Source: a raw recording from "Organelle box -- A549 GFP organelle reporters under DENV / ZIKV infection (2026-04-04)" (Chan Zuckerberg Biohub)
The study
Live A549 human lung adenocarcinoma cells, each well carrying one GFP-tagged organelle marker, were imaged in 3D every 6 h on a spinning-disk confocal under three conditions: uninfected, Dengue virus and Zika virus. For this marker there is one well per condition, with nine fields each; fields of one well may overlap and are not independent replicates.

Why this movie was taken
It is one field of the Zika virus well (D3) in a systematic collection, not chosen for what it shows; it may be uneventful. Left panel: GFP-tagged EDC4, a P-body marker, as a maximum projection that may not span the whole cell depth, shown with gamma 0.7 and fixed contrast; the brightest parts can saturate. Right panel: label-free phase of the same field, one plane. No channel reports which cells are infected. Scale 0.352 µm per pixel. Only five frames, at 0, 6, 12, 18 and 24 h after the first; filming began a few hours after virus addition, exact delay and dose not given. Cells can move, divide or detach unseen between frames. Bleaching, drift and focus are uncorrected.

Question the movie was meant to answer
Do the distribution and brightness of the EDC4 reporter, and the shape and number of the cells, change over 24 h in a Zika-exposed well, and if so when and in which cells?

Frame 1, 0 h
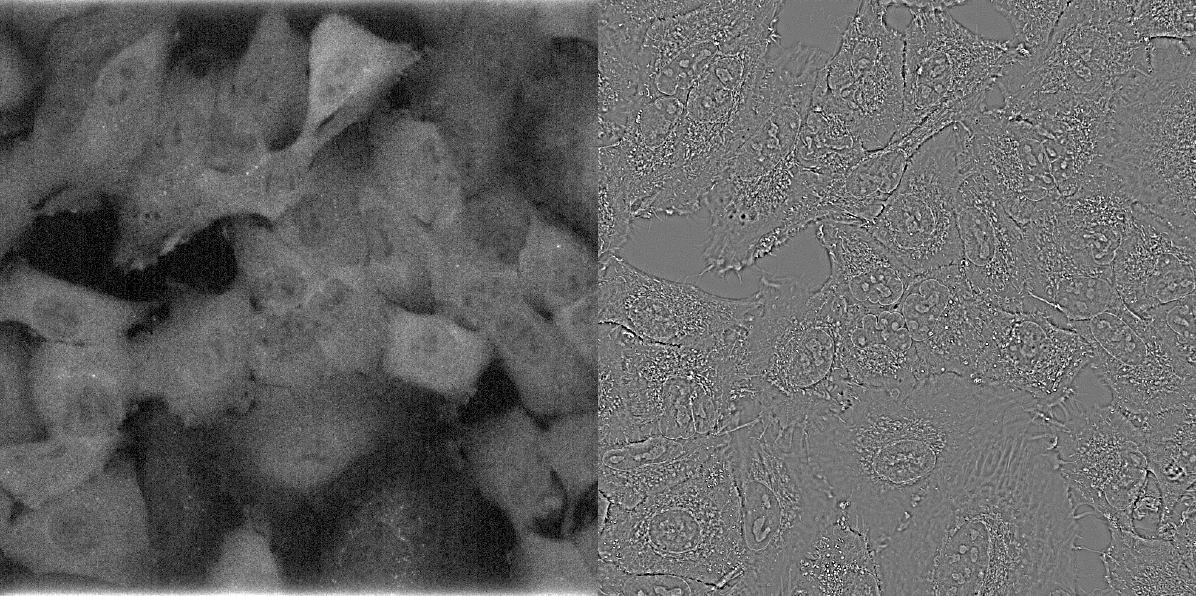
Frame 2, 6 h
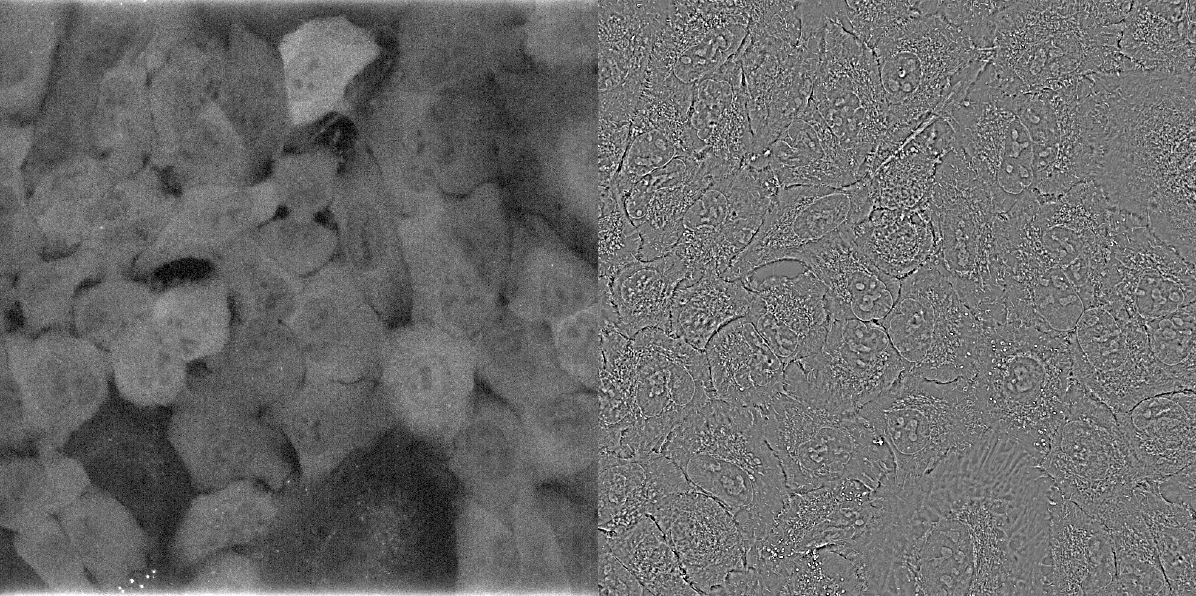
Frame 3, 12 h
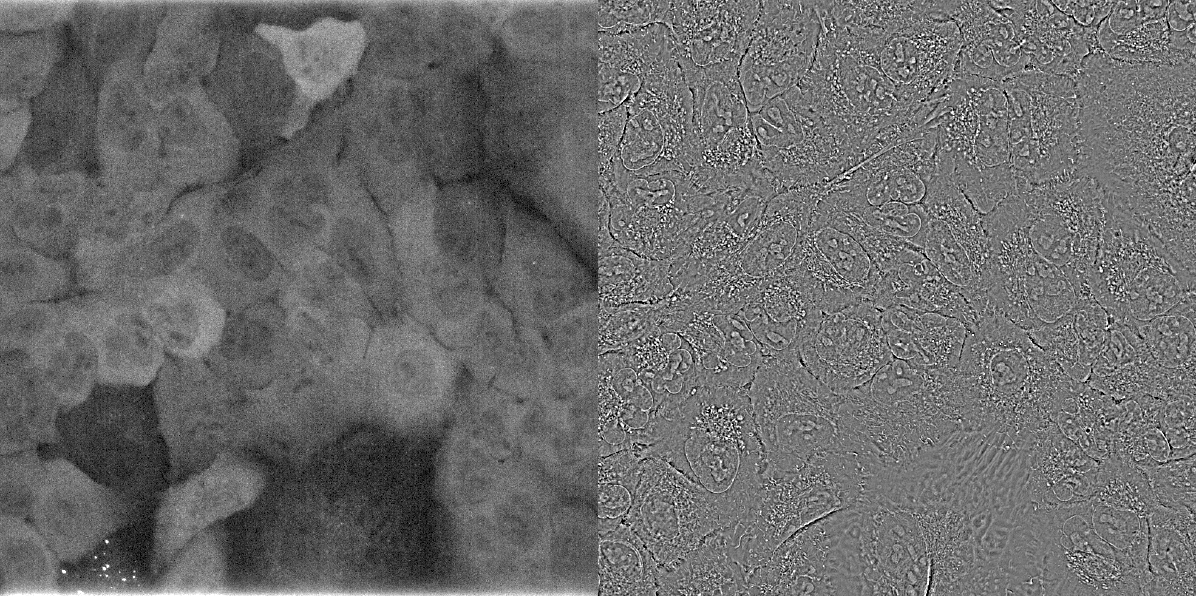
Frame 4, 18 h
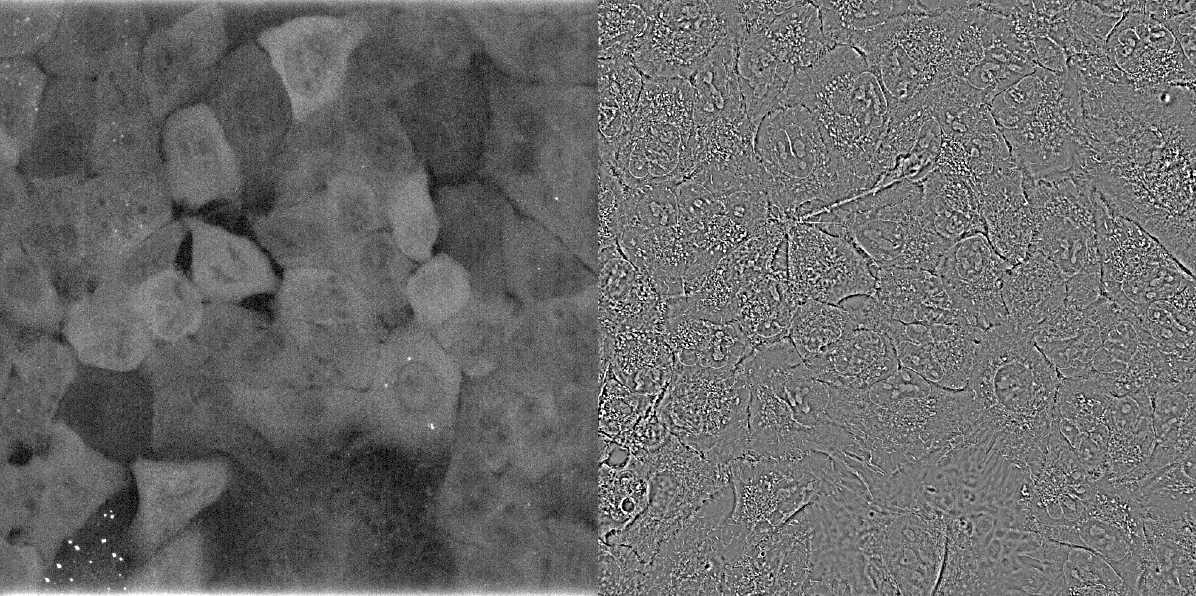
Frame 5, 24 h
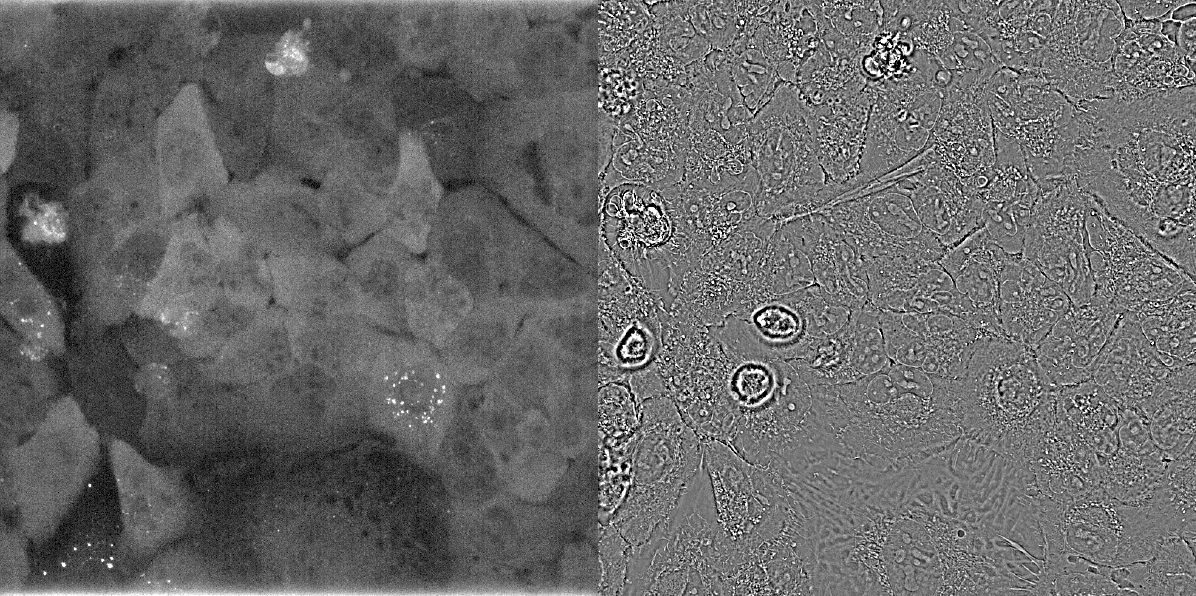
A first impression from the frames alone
One spread cell goes from three spots to a ring of more than 30 perinuclear puncta within 6 h, without obvious loss of diffuse EDC4. Seen: this cell can be followed as a bright, attached cell from 0 h. It has three isolated spots at 18 h and a crowded ring around the nucleus at 24 h. Its outline stays spread, the phase texture of its nucleus turns granular, and its diffuse signal hardly falls. Equally bright neighbours do not respond, so reporter level alone does not explain it. Known: P-bodies exchange EDC4 with the cytosol and can grow under stress, but lysosomes also crowd around nuclei. Inference: this is either a switch-like condensation in one cell or autofluorescent or GFP-loaded lysosomes before death. Retained diffuse signal fits a small condensed fraction or a source other than EDC4.

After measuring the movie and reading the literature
About thirty green spots appear around one nucleus
In a Zika-exposed well, one still-spread cell went from three bright green spots to about thirty around its nucleus within six hours; the spots tend to sit on dense grains visible without fluorescence, so they may be glowing vesicles rather than P-bodies, but this was not settled.

What cannot be done comes first. The tests that identify the spots (second emission channel, bleaching, untagged infected cells, LAMP1 and DCP1A staining, raw z stack) are not available, and Zika cannot be named as the cause: there is one well per condition and no infection marker.

The event itself is real, in one cell. A bright, spread cell beside the large flat cell, followed by its nucleus in 5 of 5 frames, has at most one faint spot until 12 h, three at 18 h and 29 at 24 h, with no negative peaks at the same threshold. Spots about 1 µm wide ring the nucleus. Diffuse cytoplasmic signal falls 4% in the last step (field 6%), and the spots hold at least 6% of the diffuse total, since some pixels saturate. The nucleus's granularity is only partly separable from a field-wide rise in phase contrast.

It recurs clearly in 1 of 5 other movies, ZIKV_5, and weakly in ZIKV_2; it is absent in one dengue and two uninfected fields. Uninfected fields contain dim cells spotted in every frame where visible, so spots as such do not mark infection.

What are they? With the panels registered from whole-field structure, the target's spots sit on phase-bright grains (z 4.1; z 6.3 for the three at 18 h), as does the ZIKV_5 ring (z 3.7). But this is 2 of 5 late-onset cells or clumps; three do not overlap clearly. The dim uninfected cells give z -0.7 to 2.0 over eight cell-frames. In the target, 25 of 92 grains carried spots at 24 h, against 3 of 70 at 18 h and 0 of 75 at 12 h. Against me: a first, misregistered test gave the opposite result, about 2 px of the shift is unexplained, the corrected target test was not blind, and at 0 h grains carry GFP more often in uninfected than in Zika fields.

My inference is that dense, probably lysosome-like vesicles became fluorescent, through GFP loading or autofluorescence, in a stressed cell (about 50%). P-body growth stays a serious rival (about 32%), because condensates can also be seen by phase imaging (PMC12914761). The projection could hide spots outside its range, or stack a spot over an unrelated grain, since phase is one plane; six-hour gaps could hide a slower rise. Gamma and saturation alter brightness but do not create spots.

No paper comes with the record. The nearest opened paper shows Zika small RNA in DCP1b-positive P-bodies of fixed A549 cells at 24 h (PMC13336449). What is left as new is the live 3-to-29 change in one cell; lysosome literature was not searched.

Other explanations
1) EDC4 condensation into enlarged P-bodies, alone or docked with RNase L bodies or stress granules. For: tagged P-body protein, roughly 1 µm spots, 6% condensed fraction fits little diffuse loss; 3 of 5 late-onset cells or clumps do not clearly overlap grains. Against: overlap in the target itself. PMC7008361 reports P-bodies unaffected by RNase L activation. About 32%. 2) Spots already present outside the projection or focus. Against: nucleus and cytoplasm stay visible, 0 spots at 12 h. About 8%. 3) Debris of a dying neighbour projected onto the cell. For: dying granular cells and rounded bodies at 24 h. Against: ring centred on this nucleus. About 6%. 4) Noise, gain or saturation: 0 negative peaks in 5 of 5 frames. Below 1%. Remainder unassigned. Zika as cause: cannot be tested (one well per condition, no infection marker).

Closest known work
Nearest opened: PMC13336449 (excerpts): fixed A549 cells, Zika, 24 h; viral small RNA in DCP1b-positive P-bodies, more UCHL3-DCP1b proximity foci. Same cell line, virus and time scale; in the excerpts read, no live imaging, no EDC4 and no onset in single cells. PMC7008361 (excerpts): A549 and U-2 OS, poly(I:C); RNase L bodies dock stably with P-bodies, themselves unaffected. PMC6613768 (excerpts): Zika and stress granules; cites Emara & Brinton (PMC1885624, could not be opened), whose title has West Nile and dengue products interfering with P-body assembly, the opposite direction. PMC5225315 (excerpts): translation repression in flavivirus infection. PMC12914761 (excerpts): lysosome-like vesicles and condensates both visible by phase imaging. Left as new: the live 3-to-29 change in one cell and its overlap with phase grains.

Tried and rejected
First overlap test, panels split at column 600, gave the opposite answer (24 h: observed 14.7 against rotation null 20.3). Field-wide registration in four movies showed a misregistration, and the test was replaced. The overlap map came from the same call as the registration, so the corrected target test is not blind; the ZIKV_5 ring was tested afterwards and agrees, but the ZIKV_5 flat cell and two other ZIKV_1 objects do not. Do all grains glow? Mostly not: 0-1.3% carried spots in Zika fields. But GFP at grains exceeds its null at 0 h in all six movies, and spots sat on 4.4% of grains in uninfected_3 and 2.0% in uninfected_6 at 0 h, more than in any Zika field; unexplained, and it weakens the two-class contrast. Two last literature searches, one on lysosomes, were refused at the limit, so the vesicle reading was not checked in print.

